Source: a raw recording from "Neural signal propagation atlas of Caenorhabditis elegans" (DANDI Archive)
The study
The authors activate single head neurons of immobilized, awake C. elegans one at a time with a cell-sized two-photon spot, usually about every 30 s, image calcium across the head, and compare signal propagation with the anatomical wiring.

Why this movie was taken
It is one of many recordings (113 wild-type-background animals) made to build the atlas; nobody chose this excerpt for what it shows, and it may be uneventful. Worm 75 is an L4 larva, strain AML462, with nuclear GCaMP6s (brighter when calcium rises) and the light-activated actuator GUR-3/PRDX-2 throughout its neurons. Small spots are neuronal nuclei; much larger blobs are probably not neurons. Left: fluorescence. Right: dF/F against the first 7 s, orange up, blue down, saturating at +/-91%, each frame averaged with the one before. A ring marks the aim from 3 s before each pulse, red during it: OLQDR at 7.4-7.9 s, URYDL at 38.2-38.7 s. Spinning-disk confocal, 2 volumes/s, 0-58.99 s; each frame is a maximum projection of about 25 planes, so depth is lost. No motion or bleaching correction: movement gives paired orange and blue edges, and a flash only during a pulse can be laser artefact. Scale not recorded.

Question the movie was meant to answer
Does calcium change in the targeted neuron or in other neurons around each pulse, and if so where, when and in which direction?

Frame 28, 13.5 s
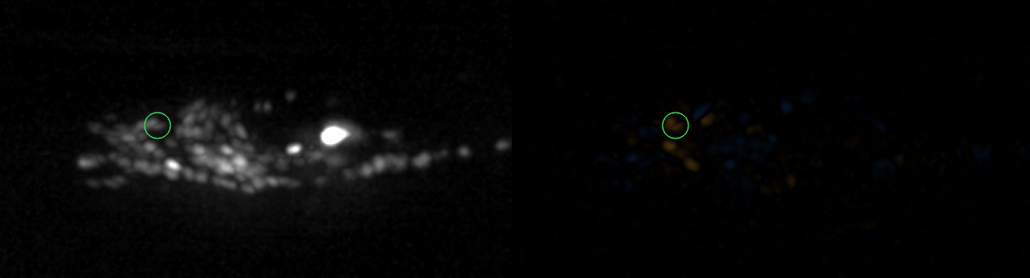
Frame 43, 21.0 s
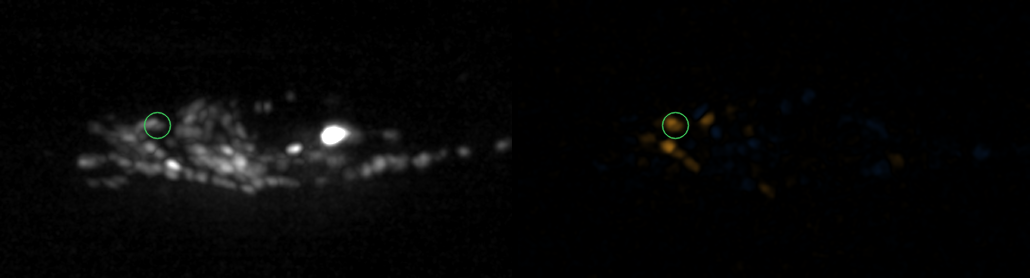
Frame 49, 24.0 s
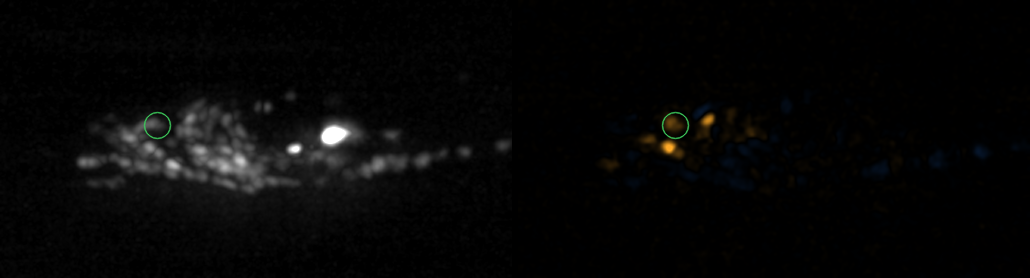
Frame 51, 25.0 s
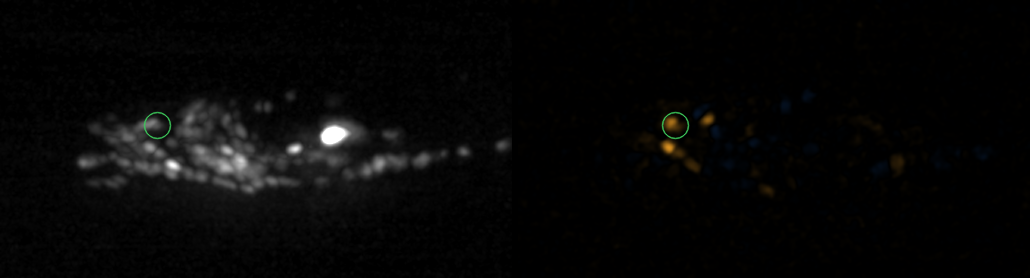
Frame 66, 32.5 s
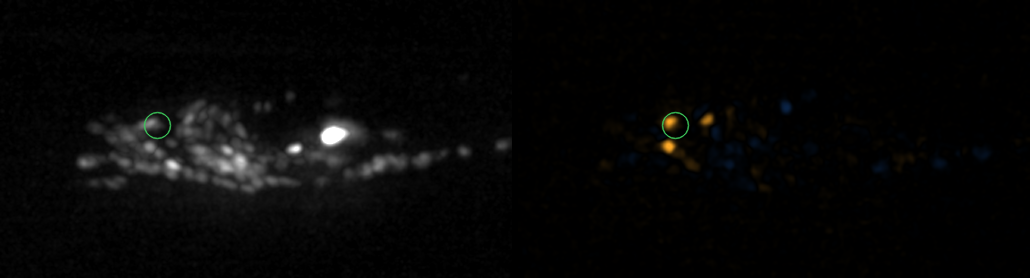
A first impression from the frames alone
OLQDR target may hold two units: one that rises and fades, and one that ramps without returning. Seen: at 13.5-21.5 s the gain inside the ring is two-lobed (notched at 13.5 s, two peaks at 21.5 s). The lobe behind the aim centre is a weak shoulder at 23.5-25 s and is essentially gone by 28.5-32 s, while the nose-side lobe strengthens to the end. The earlier notes treated this as one nucleus growing in place. Inference: the two lobes straddle the aim, so the lit neuron could be the transient one, up for roughly 15-20 s and then recovering, while the long ramp belongs to an adjacent follower or a directly co-illuminated cell. That would change which cell counts as the responder and turn the 'sustained' OLQDR response into an ordinary transient. Alternatives are one nucleus changing position in depth, or uneven baseline within one nucleus.

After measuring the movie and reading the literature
Two neighbouring spots hide inside one laser target
What looked like one laser-targeted nerve cell slowly brightening is probably two touching nuclei, a dim one that brightens and fades within about 25 seconds and a brighter one that keeps climbing, and this recording cannot show which of them the laser drove.

What cannot be settled comes first. The clip is a depth projection of one pulse in one animal, without colour identities, so it cannot name either body under the ring or show that the laser caused either change.

What is seen is clear. A 0.5 s pulse aimed at the labial sensory neuron OLQDR appears to leave its target brightening for the rest of the minute, but two parts of that target behave differently. The nose-side part climbs from 35 to about 87 counts and does not return. The dimmer part just behind the aim gains about 70% by 20.5 s, is half decayed at 26 s and is close to baseline at 33-35 s. How complete the return is depends on the halo subtracted from its neighbour; the fall does not. Its rise and return were the largest of 79 spots.

Motion does not explain it: drift was below 0.4 pixel, odd and even sweeps agree, and a single sliding or blurring body leaves about twice the error of two bodies. The same test on three other ramping nuclei showed little or no gain from a second body. Two abutting nuclei are therefore the best reading, about 85%, although the rear one shows only a shoulder at baseline.

Which one was driven is close to open. The flash lies on the aim, nearer the rear body, and adds 13.5 counts there against 1.5 at the front. But the front body has the largest step at the pulse of all 78 spots, even though much of it continues a rise that began earlier. I first took the front ramp for shared network activity, from raw correlations of 0.90 and 0.85 with two outside nuclei; after detrending these fall to 0.29 and 0.07, so that claim is withdrawn. The rear body as mainly lit cell stands at about 50%; both driven, or the front as OLQDR, at about 35%.

In 2 of 5 other movies a spot at the ring's edge follows a different course from the target, by eye; none targets OLQDR.

The projection itself could produce the apparent single cell, since it stacks cells from different depths and keeps the brightest; averaging with the previous frame affects only the right panel, not these measurements. The authors extract traces in 3D with tracking and may already separate the two. Masking of a dim nucleus by a bright neighbour is established (PMC4894571). What remains is a caution: a sustained OLQDR response should not be read from this clip.

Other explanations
1. Both units driven, by co-illumination or fast coupling, or the front unit is OLQDR (about 35%). For: both step at the pulse, the front most of 78 spots. Against: flash nearer the rear; the front was already rising before it.
2. One cell with uneven parts, nucleus plus spill (about 10%). For: rear unit dim and adjacent, no separate baseline peak, only a shoulder. Against: GCaMP is nuclear; one part returns while the other more than doubles.
3. One nucleus moving or changing depth (about 5%). For: depth is lost. Against: front centre fixed to about 1 px; odd and even sweeps agree; one-body models fail.
4. Rear transient spontaneous (about 15%, overlaps the others). For: one pulse, no repeat; nucleus (158,153) also rises and later falls; no rear response to the URYDL pulse, which gives no replicate. Against: step at the pulse, t=5.1 (frames treated as independent), exceeded by two of 78 spots.
5. Laser or display artefact (below 2%): the flash ends within about 1 s, the lobe peaks 13 s later, and it is in the linear left panel.

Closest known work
Nearest: PMC4894571 (opened): in dense worm heads a dark nucleus beside a bright one is masked and fused with it (18.9% missed by a conventional method). Same: the optical cause. Left as new: only one worked example in which the fused pair sits under a stimulation target and the halves have different time courses.
PMC10632145 (opened): same recordings; off-target responses tested in aggregate.
PMC11228852 (opened): GUR-3/PRDX-2 transients have rise and fall times similar to odour responses, consistent with a transient; no such lobes.
PMC3145979 (opened): OLQ calcium transients to nose touch; different stimulus.
PMC13014349, PMC10515957 (search results only): off-target two-photon stimulation; demixing of projected volumes.

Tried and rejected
Rejected as causes: drift, at most 0.35 px; sweep direction, odd and even frames agree; halo, which alters the residual but not the fall; one shifted or blurred body; chance in dim pixels, 0 of 6,972.
Went against my reading: front step largest of 78 spots; shared-ramp correlation largely lost on detrending; no separate baseline peak for the rear unit; in frames 61-71 and later the second Gaussian moves to (156-157,128-130) and its amplitude is not meaningful; two-Gaussian rms gains over one Gaussian are modest (1.27 to 1.04 at best-lit bin); second-to-first SVD ratio 0.12 is inside the other movies' 0.05-0.23, not discriminating; rear lobe silent at the second pulse (13.5 to 13.6 counts), uninformative because the aim moved.
A first fitting script failed on bounds and was rerun.

